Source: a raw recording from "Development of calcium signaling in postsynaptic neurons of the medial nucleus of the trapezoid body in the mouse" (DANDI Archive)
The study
The MNTB is a relay of glycinergic neurons in the auditory brainstem, each driven by a giant glutamatergic synapse, the calyx of Held. The authors imaged calcium in brainstem slices from mice aged one day to three weeks, spanning hearing onset (about day 12), during transmitter receptor agonists or trains of electrical stimuli.

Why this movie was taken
It is one of many recordings made to compare ages and stimuli, not chosen for what it shows. Slice from a male mouse, postnatal day 14, stimulated electrically at 100 Hz; stimulus times are not stored. Widefield GCaMP fluorescence, brighter when calcium rises. Left: fluorescence at fixed contrast, not corrected for bleaching or motion. Right: dF/F against each pixel's running 40 s median after removing a linear trend (black -2.8%, dark grey none, white +8.4%); slow or sustained changes are suppressed. Paired light and dark edges there suggest movement; horizontal bands or uniform shifts may be optical. The clip runs 0 to 238.4 s in 120 frames, about 2 s apart (every second raw frame, pixels binned 4x4). Scale not recorded; orientation may be rotated or mirrored.

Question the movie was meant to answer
Does calcium in MNTB neurons at this age change during 100 Hz electrical stimulation, and if so in which cells, when and for how long?

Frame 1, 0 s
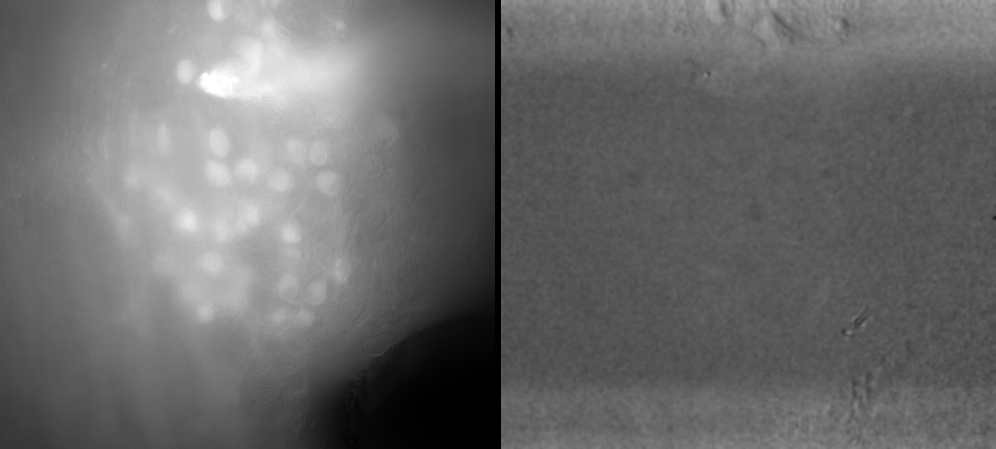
The MNTB principal neurons are at rest or nearly so: a few dozen rounded cell bodies glow with baseline GCaMP, yet none stands out in dF/F, where the nucleus is almost uniformly grey. The lighter bands along two edges cross cells and background alike, so they are probably optical, and the small paired light and dark edges suggest slight tissue movement. Baseline brightness reflects indicator amount, focus and depth as well as calcium, so the brighter somata need not be the more active ones.

From other work, each principal neuron is driven by one calyx of Held, which releases glutamate onto AMPA and NMDA receptors around the soma. The neuron fires and releases glycine onto its targets, turning excitation from the opposite ear into precisely timed inhibition. Calcium can enter through voltage-gated channels and NMDA receptors, and can be released from stores; buffers, pumps and mitochondria then clear it.

At P14, just after hearing onset, synapses are faster and NMDA currents are shrinking. A 100 Hz train tests whether such a synapse still loads the soma with calcium. Only neurons whose input axons survive slicing and are recruited should respond. GCaMP will sum the spikes into one slower transient.

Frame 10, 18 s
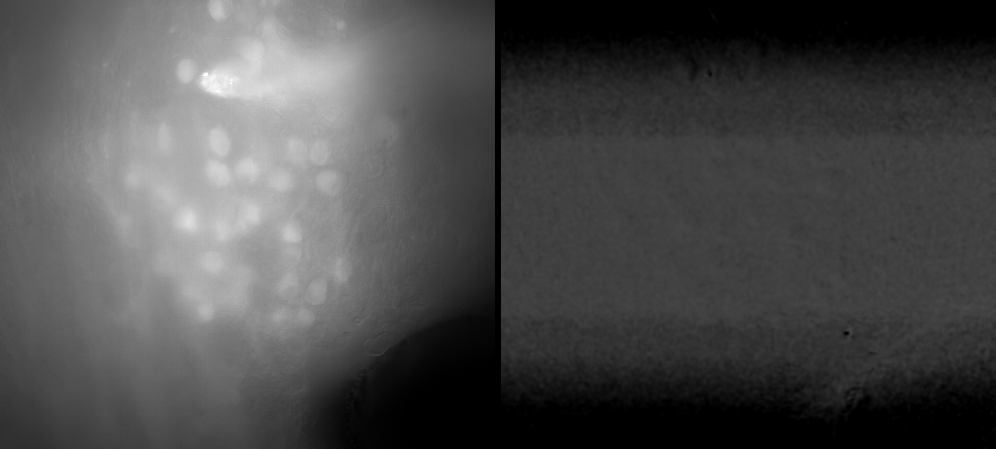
The principal neurons stay near their resting calcium level through these 18 s: the same somata keep their baseline glow, and none shows a cell-shaped rise in dF/F. The only sizeable changes ignore cell borders. The bands at two edges of the field turn from lighter to darker across neurons and empty background alike, which fits a shift in illumination or readout better than a fall in calcium.

Around 12 s, thin edges appear beside several somata, and a bright crescent with a dark spot flanks the brightest structure. They have faded by 18 s, so the slice probably shifted slightly, rather than these cells firing.

Either the 100 Hz train has not yet arrived, or it has failed to load these somata detectably; without stimulus times the two cannot be separated. Calcium summed over a train usually outlasts the spikes, although a small, brief transient could fall between sampled frames. Sparse spontaneous firing, if present, is also below detection here.

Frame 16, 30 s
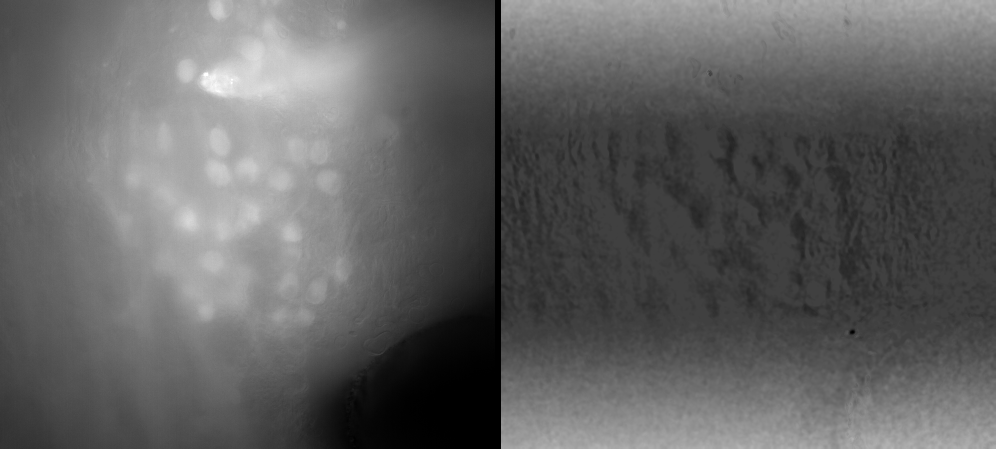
The principal neurons still show no calcium response to the 100 Hz train. From 18 to 28 s the somata hold their baseline glow, and the nucleus stays nearly flat in dF/F. Only the edge bands flicker between lighter and darker, across neurons and empty background alike.

At 30 s dark patches appear through the nucleus, but they probably do not mean that calcium has fallen. Many lie along the same flank of neighbouring somata instead of filling the cell bodies, and fine ripples run through the surrounding tissue as well. The slice does not jump at this moment; it has been drifting slowly, by a small fraction of a soma diameter over the interval. The patches arrive with an abrupt change of the edge bands and a dimming of the central field by less than 0.5%, so an optical step has probably made the gradual displacement visible.

A real loading of the somata should brighten whole cell bodies and then decay, and no neuron does this here.

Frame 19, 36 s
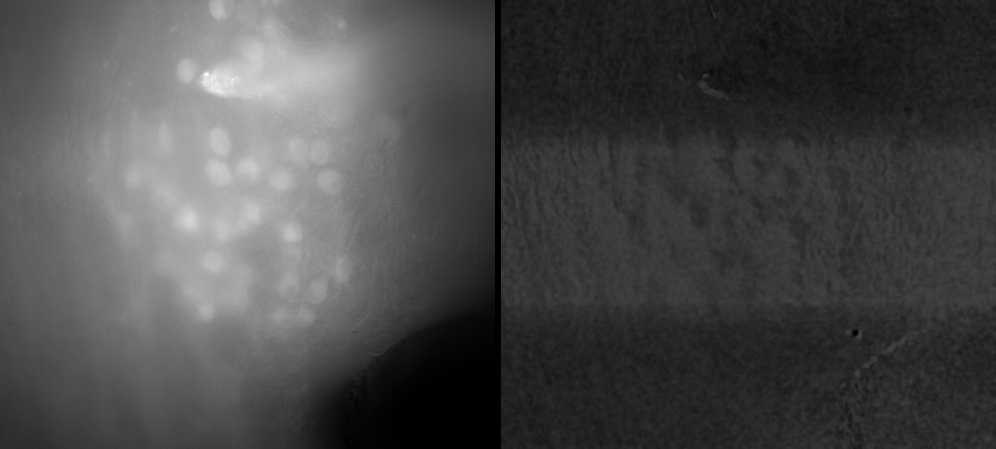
The principal neurons still show no loading with calcium: between 30 and 36 s no soma brightens as a whole cell, and none shows a rise and decay that would mark a response to the 100 Hz train.

The dark patches seen at 30 s stay beside the same somata through 34 s and have weakened by 36 s, when the broad bands switch from light to dark across cells and background together. The slice itself makes no matching jump; it goes on drifting slowly in one direction. The patches therefore probably track an optical state of the recording laid over a gradual displacement, rather than neurons pumping calcium below rest and then recovering. The crescent beside the brightest structure and the thin light line along the tissue border at 36 s fit the same slow drift.

A brief response could still be missed between samples, but no sustained calcium load is evident yet.

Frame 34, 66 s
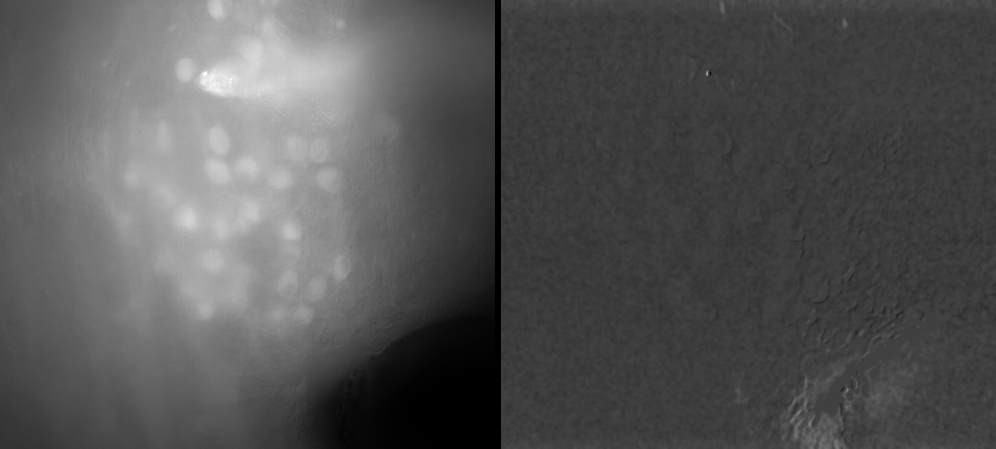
The principal neurons still do not load with calcium; what happens here is that the slice moves. Around 52 s many somata across the nucleus gain a dark flank and a light flank facing the same way, as expected when bright cell bodies slide sideways together. Synaptically driven calcium should instead fill individual somata and decay, with timing and size depending on each neuron's input.

At 56 s light patches and ripples spread through the nucleus and neighbouring neuropil, but they have mostly faded by 60 s and come with opposite, dark bands at the field edges, so movement plus an optical change explains them better than neuropil activity.

The glow at the tissue margin lasts longer, but lies where baseline fluorescence is low and no somata are resolved. It is probably tissue or scattered light shifting there.

By 66 s the somata sit slightly displaced with similar baseline glow. The flat dF/F therefore partly reflects the running median adapting to their new position, not a return.

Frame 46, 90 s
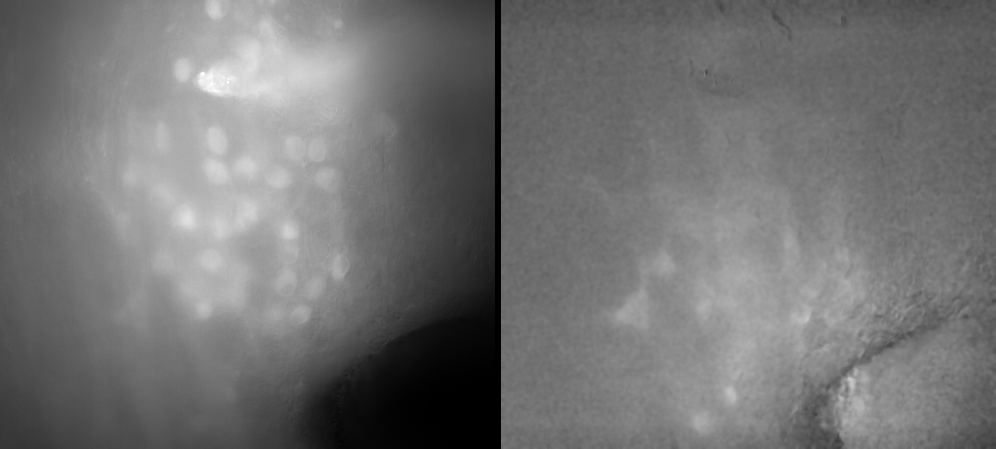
Calcium now rises across the nucleus, the first plausible response to the 100 Hz train. At 88 s no soma stands out, but by 90 s nearly all the tracked neurons and the neuropil between them are about 2–5% brighter, and the slice hardly moves during this step. The onset therefore falls within one 2 s interval, as expected when a train begins.

A few cells stand out from this diffuse rise as whole, one-signed patches: some near the tissue border, two beyond the end of the nucleus, and an angular cell and its neighbour on the flank. The angular cell was barely visible at rest, so a dim baseline did not mean an inactive neuron. Most bright resting somata rise too, but barely beyond their surroundings, so it is too early to infer selective recruitment. The diffuse part probably mixes neuropil with out-of-focus somata. Tissue far from the nucleus and the tissue-free area lift by less than 2%, so scattered light or an optical change may add a little.

The dark flanks at 70–78 s fit movement, and the bands at 82 s an optical change. Synaptic drive and direct electrical excitation cannot yet be separated.

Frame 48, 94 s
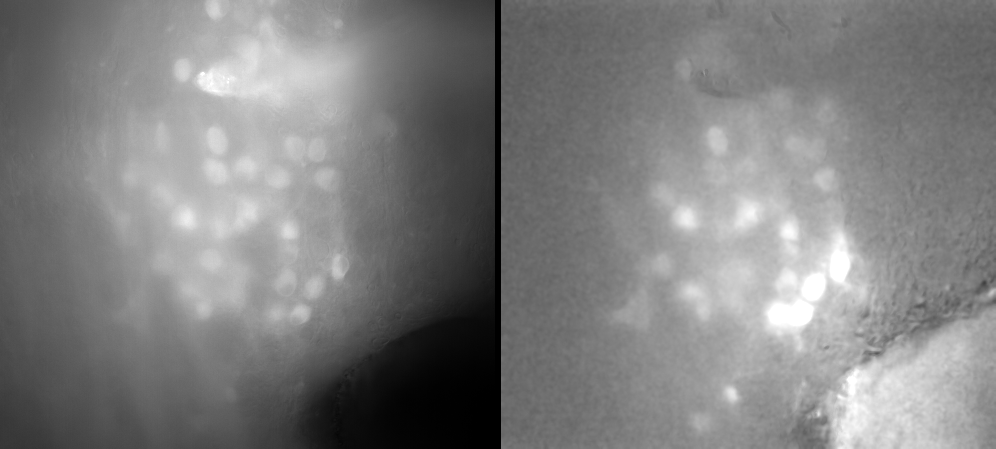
Calcium now clearly loads the principal neurons. By 92 s both the marginal neurons and many deeper ones, as far as the opposite end of the nucleus, stand out as whole cell bodies, so the response is widespread and graded. My suggestion at 90 s that most bright somata barely rose beyond their surroundings no longer holds.

Between 92 and 94 s the cells diverge. The four neurons along the margin nearest the tissue-free area keep climbing, to about 10–14% above rest, and so are still taking in calcium faster than they clear it. Deeper somata are levelling off near 5–8%. The angular cell at the flank reached about 4% by 90 s and simply stays there; it only looks less distinct because its surroundings have brightened. An early plateau would fit a balance between influx and clearance, or firing that fails during the train.

Stronger marginal responses could mean better-preserved inputs, direct excitation or sharper focus. One marginal cell brightens around a dimmer centre, perhaps its nucleus. The brightest resting structure barely rises above the background; it may be damaged. The tissue-free area brightens too, probably partly from scattered light.

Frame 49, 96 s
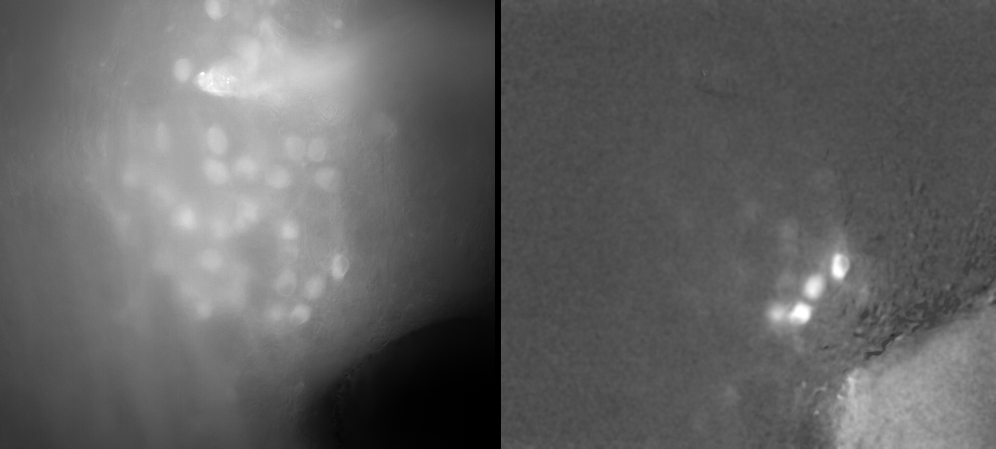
The neurons are now clearing their calcium, which makes the 94 s rise a true transient. Within one 2 s step, the somata deep in the nucleus lose some three quarters or more of their rise, and the angular flank cell, which had held a plateau, falls with them. The four marginal neurons lose only about 40–50% and stay 5–9% above rest. A fall shared by cells that were still climbing and cells that had levelled off is most simply explained by the end of the train, roughly 6 s after onset: influx has stopped while buffers, pumps and mitochondria remove the load. Synchronous failure of synaptic drive would look similar.

The marginal cells probably outlast the others because they took in more calcium, which clears more slowly, but continued firing or damage near the tissue border could also prolong it. The outermost soma again shows a dim, off-centre oval, probably a nucleus holding little GCaMP or responding less.

Tissue outside the neurons dims too, so part of the 94 s lift was field-wide. The tissue-free area stays bright as the deep cells fade, which weakens my suggestion of light scattered from them.

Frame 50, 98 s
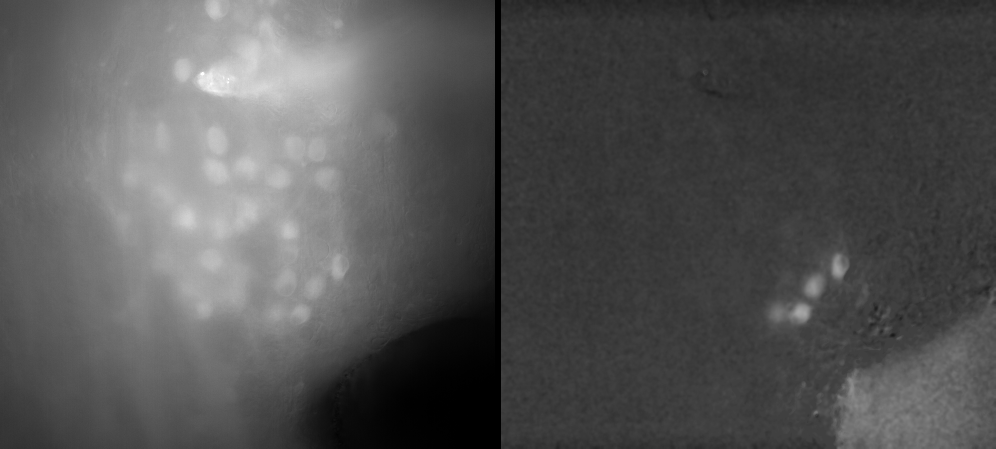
The marginal neurons are now clearing their calcium too. All four fall together and keep roughly their order of brightness, while the deep somata have sunk into the background. A shared decline fits the end of a common drive, with pumps, exchangers and mitochondria removing the load. It makes continued strong firing or irreversible damage at the cut edge, which I raised at 96 s, less likely.

The whole field darkens as well, so part of the drop is optical, but the somata also lose contrast against adjacent tissue. The faintest of the four loses roughly half its contrast in this 2 s step. From other work, GCaMP usually releases calcium faster than that, so slow clearance probably contributes.

The outermost soma keeps its dim oval as the surrounding cytoplasm fades, supporting a nucleus with little indicator. A faint streak leaving this cell, perhaps a proximal dendrite or axon, has also nearly faded.

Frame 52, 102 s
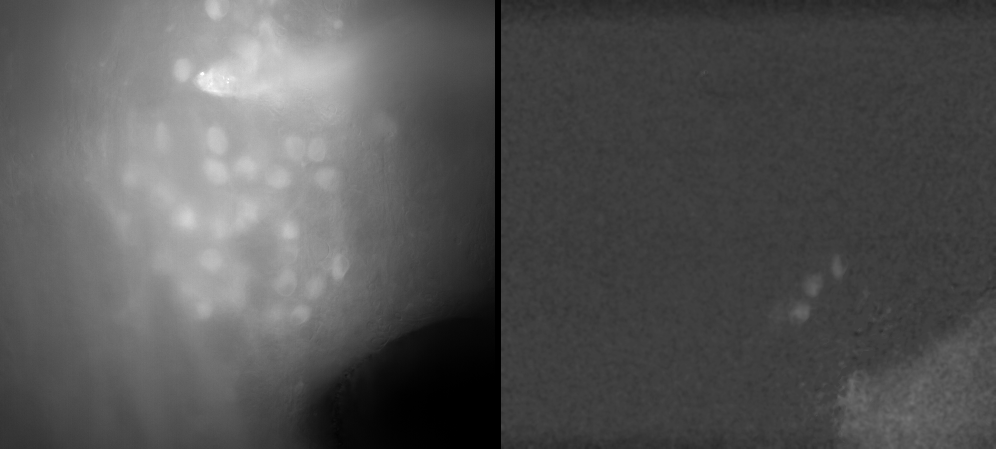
The marginal neurons are nearing the end of their calcium transient, over 10 s after the response became clear. In the three brightest somata, dF/F falls smoothly through 100 s to perhaps a third of its 98 s height by 102 s. The faintest of the four has nearly reached background. Adjacent tissue changes little now, so field-wide dimming explains much less of this decline than before.

A steady fall over several seconds, with no fresh rise, suggests that strong drive has stopped and extrusion and mitochondrial uptake are removing the residual load. From other work, GCaMP unbinding is usually faster, though its calcium buffering can prolong the tail.

The deep somata stay flat, so no second train is evident. In the outermost cell the last signal is a strip along one side, while its dim oval shows no late brightening, as expected if the nucleus holds little GCaMP.

The tissue-free area is fading as well, but a small light change there gives a large dF/F.

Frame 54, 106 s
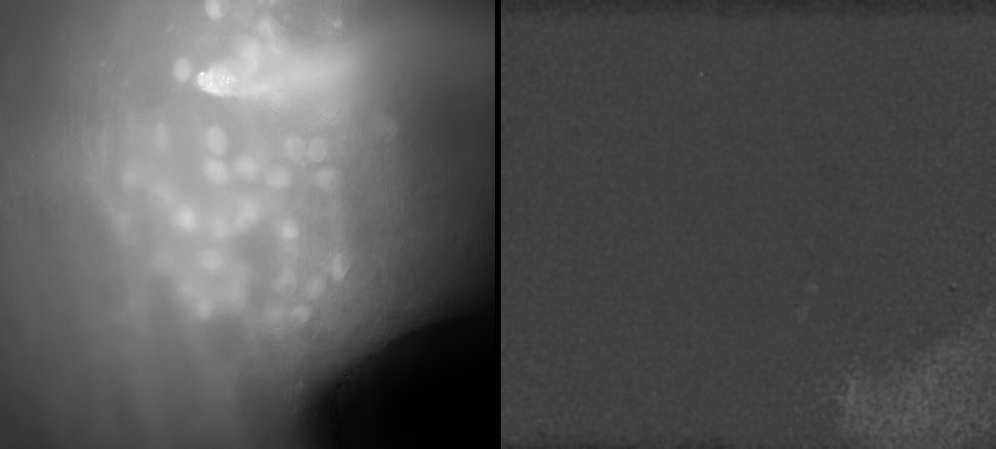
The marginal neurons have almost finished clearing their calcium, so the response has been reversible, with no second rise so far. The three remaining somata keep fading through 104 s. By 106 s only faint traces are left in two of them, while the outermost cell, which showed the dim oval, has reached background first. They therefore end slightly apart, probably because of different calcium loads, buffering or extrusion, although small differences in focus could matter this close to the noise.

The visible transient, about 16 s from its first hint, occupies less than half of the 40 s median window, so the baseline filter alone is unlikely to have erased it. These somata also keep their resting glow and shape in raw fluorescence, which argues against rupture or dye loss during this response.

The dark bands at 104 s cross cells and empty background and vanish by 106 s, so they are optical rather than calcium falling below rest.

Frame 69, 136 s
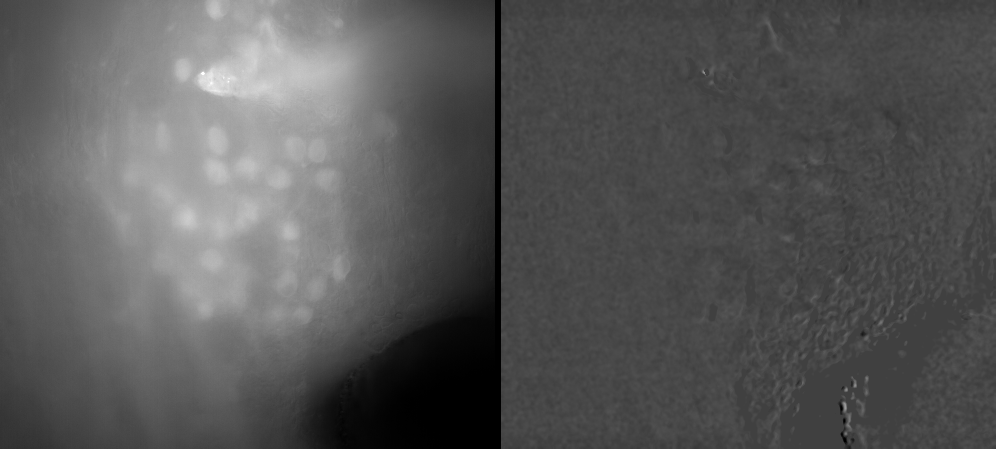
The principal neurons finish clearing their calcium and rest: the last traces in the marginal somata are gone by 112 s, and no whole-cell rise builds again through 136 s. The cells that responded keep their resting glow, so the response looks like one reversible episode so far. This silence means no second effective drive, but cannot show whether the synapses have recovered.

The slice itself moves between 112 and 116 s. A dark line opens along its cut border, and nearby somata gain edges that fade with distance from that border. The change stays nearly fixed through 126 s, unlike a calcium decay, and is gone by 132 s, either because the tissue moved back or because the running baseline adapted. It could reflect tissue relaxation or bath flow.

At 136 s a few somata and a process-like streak near the brightest structure look faintly lighter, but ripples accompany them, so renewed movement or refocusing is likelier than firing.

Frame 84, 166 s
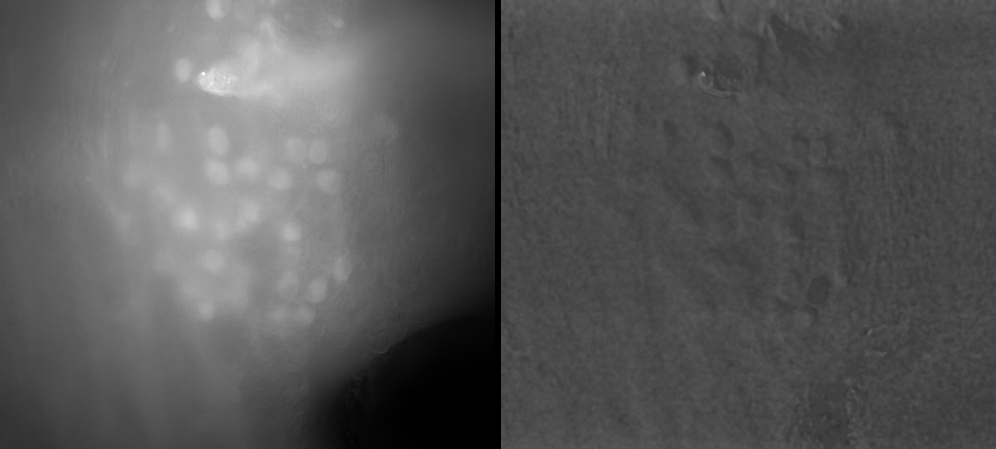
The principal neurons show no second network response between 136 and 166 s, but one of them has probably begun to load with calcium again on its own. This is the second marginal neuron from the outer end of the group that responded most. Its raw glow was steady at about 6% above the adjacent tissue until 150 s, then climbs to about 8% by 166 s, while the other former responders do not rise comparably. The faint lightening elsewhere at 136 s did not grow into a transient.

In dF/F this same soma looks darker as a whole cell at 162–166 s. That does not mean calcium is below rest: its raw glow is rising, so the running baseline, which probably spans brighter moments of the same cell, has moved above it. A rise this slow is not like the train response, which appeared within 2 s and involved the whole nucleus. Sparse firing, a leak or failing clearance are possible.

The slice also drifts. From 142 to 156 s many somata and fibre-like ripples gain shared relief-like edges, which vanish at 160 s and return weakly with largely opposite sign. Refocusing could contribute, but should alter neighbours too.

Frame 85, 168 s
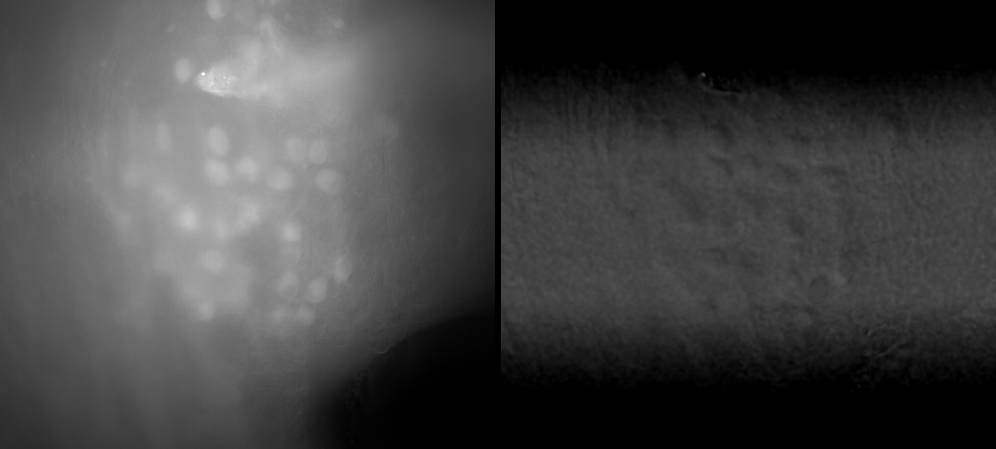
One former responder stays above its earlier calcium level at 168 s while the rest of the nucleus is quiet. The second marginal neuron keeps a raw glow about 8% above the adjacent tissue, the level reached at 166 s and clearly above the 6% it held until 150 s. In the central part of the nucleus, where dF/F stays near its earlier level, no other soma brightens as a whole cell.

This soma has lost much of its dark contrast in dF/F and has a light edge beside it. Movement or the running baseline can do that within one frame, so dF/F is a poor guide to this cell; the raw glow shows no loss of the slow rise.

The abrupt dark bands on either side probably do not report calcium falling. They cut straight across neurons, neuropil and the tissue-free area alike within one 2 s step, whereas the marginal neurons took several seconds to clear the earlier load. A brief illumination or readout change fits better. Where dF/F is driven to its lower limit, a small response could be hidden.

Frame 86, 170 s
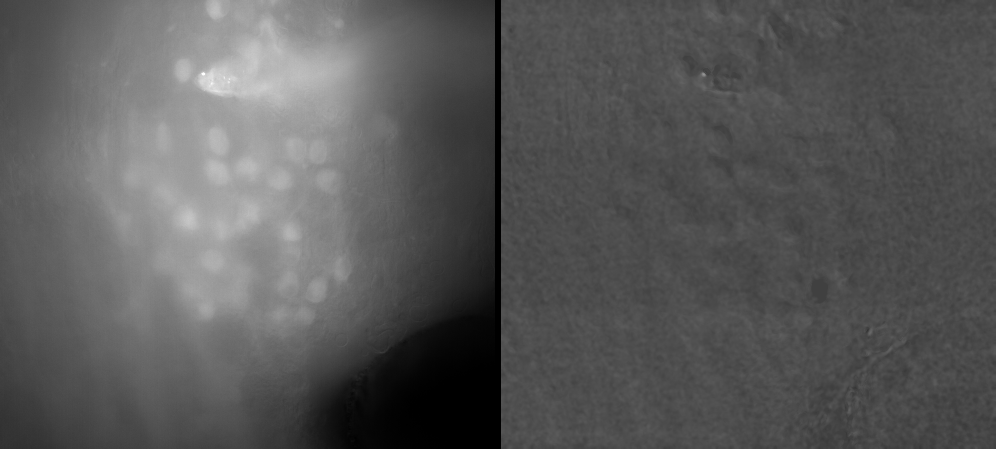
The second marginal neuron goes on brightening at 170 s, while the other principal neurons remain quiet across the whole nucleus. Its raw glow is now nearly 9% above the adjacent tissue, and centre and periphery of the soma rise together, as expected if calcium, and not the cell's position, is changing. In dF/F it is again darker as a whole cell, because its baseline has been lifted by the brighter values around it; this is not calcium falling below rest.

None of its three former partners joins it. A second train should have raised several marginal somata and the neuropil within a frame or two, so a process private to this neuron is likelier: renewed firing, calcium leaking through a damaged membrane, or clearance that no longer keeps up.

The dark bands vanish within 2 s and leave every soma's resting glow intact, which confirms an optical change. The earlier load took over 10 s to clear in the marginal cells, so a comparable response hidden there at 168 s should still be visible. Thin crescents beside other somata suggest that the slice still sits slightly displaced.

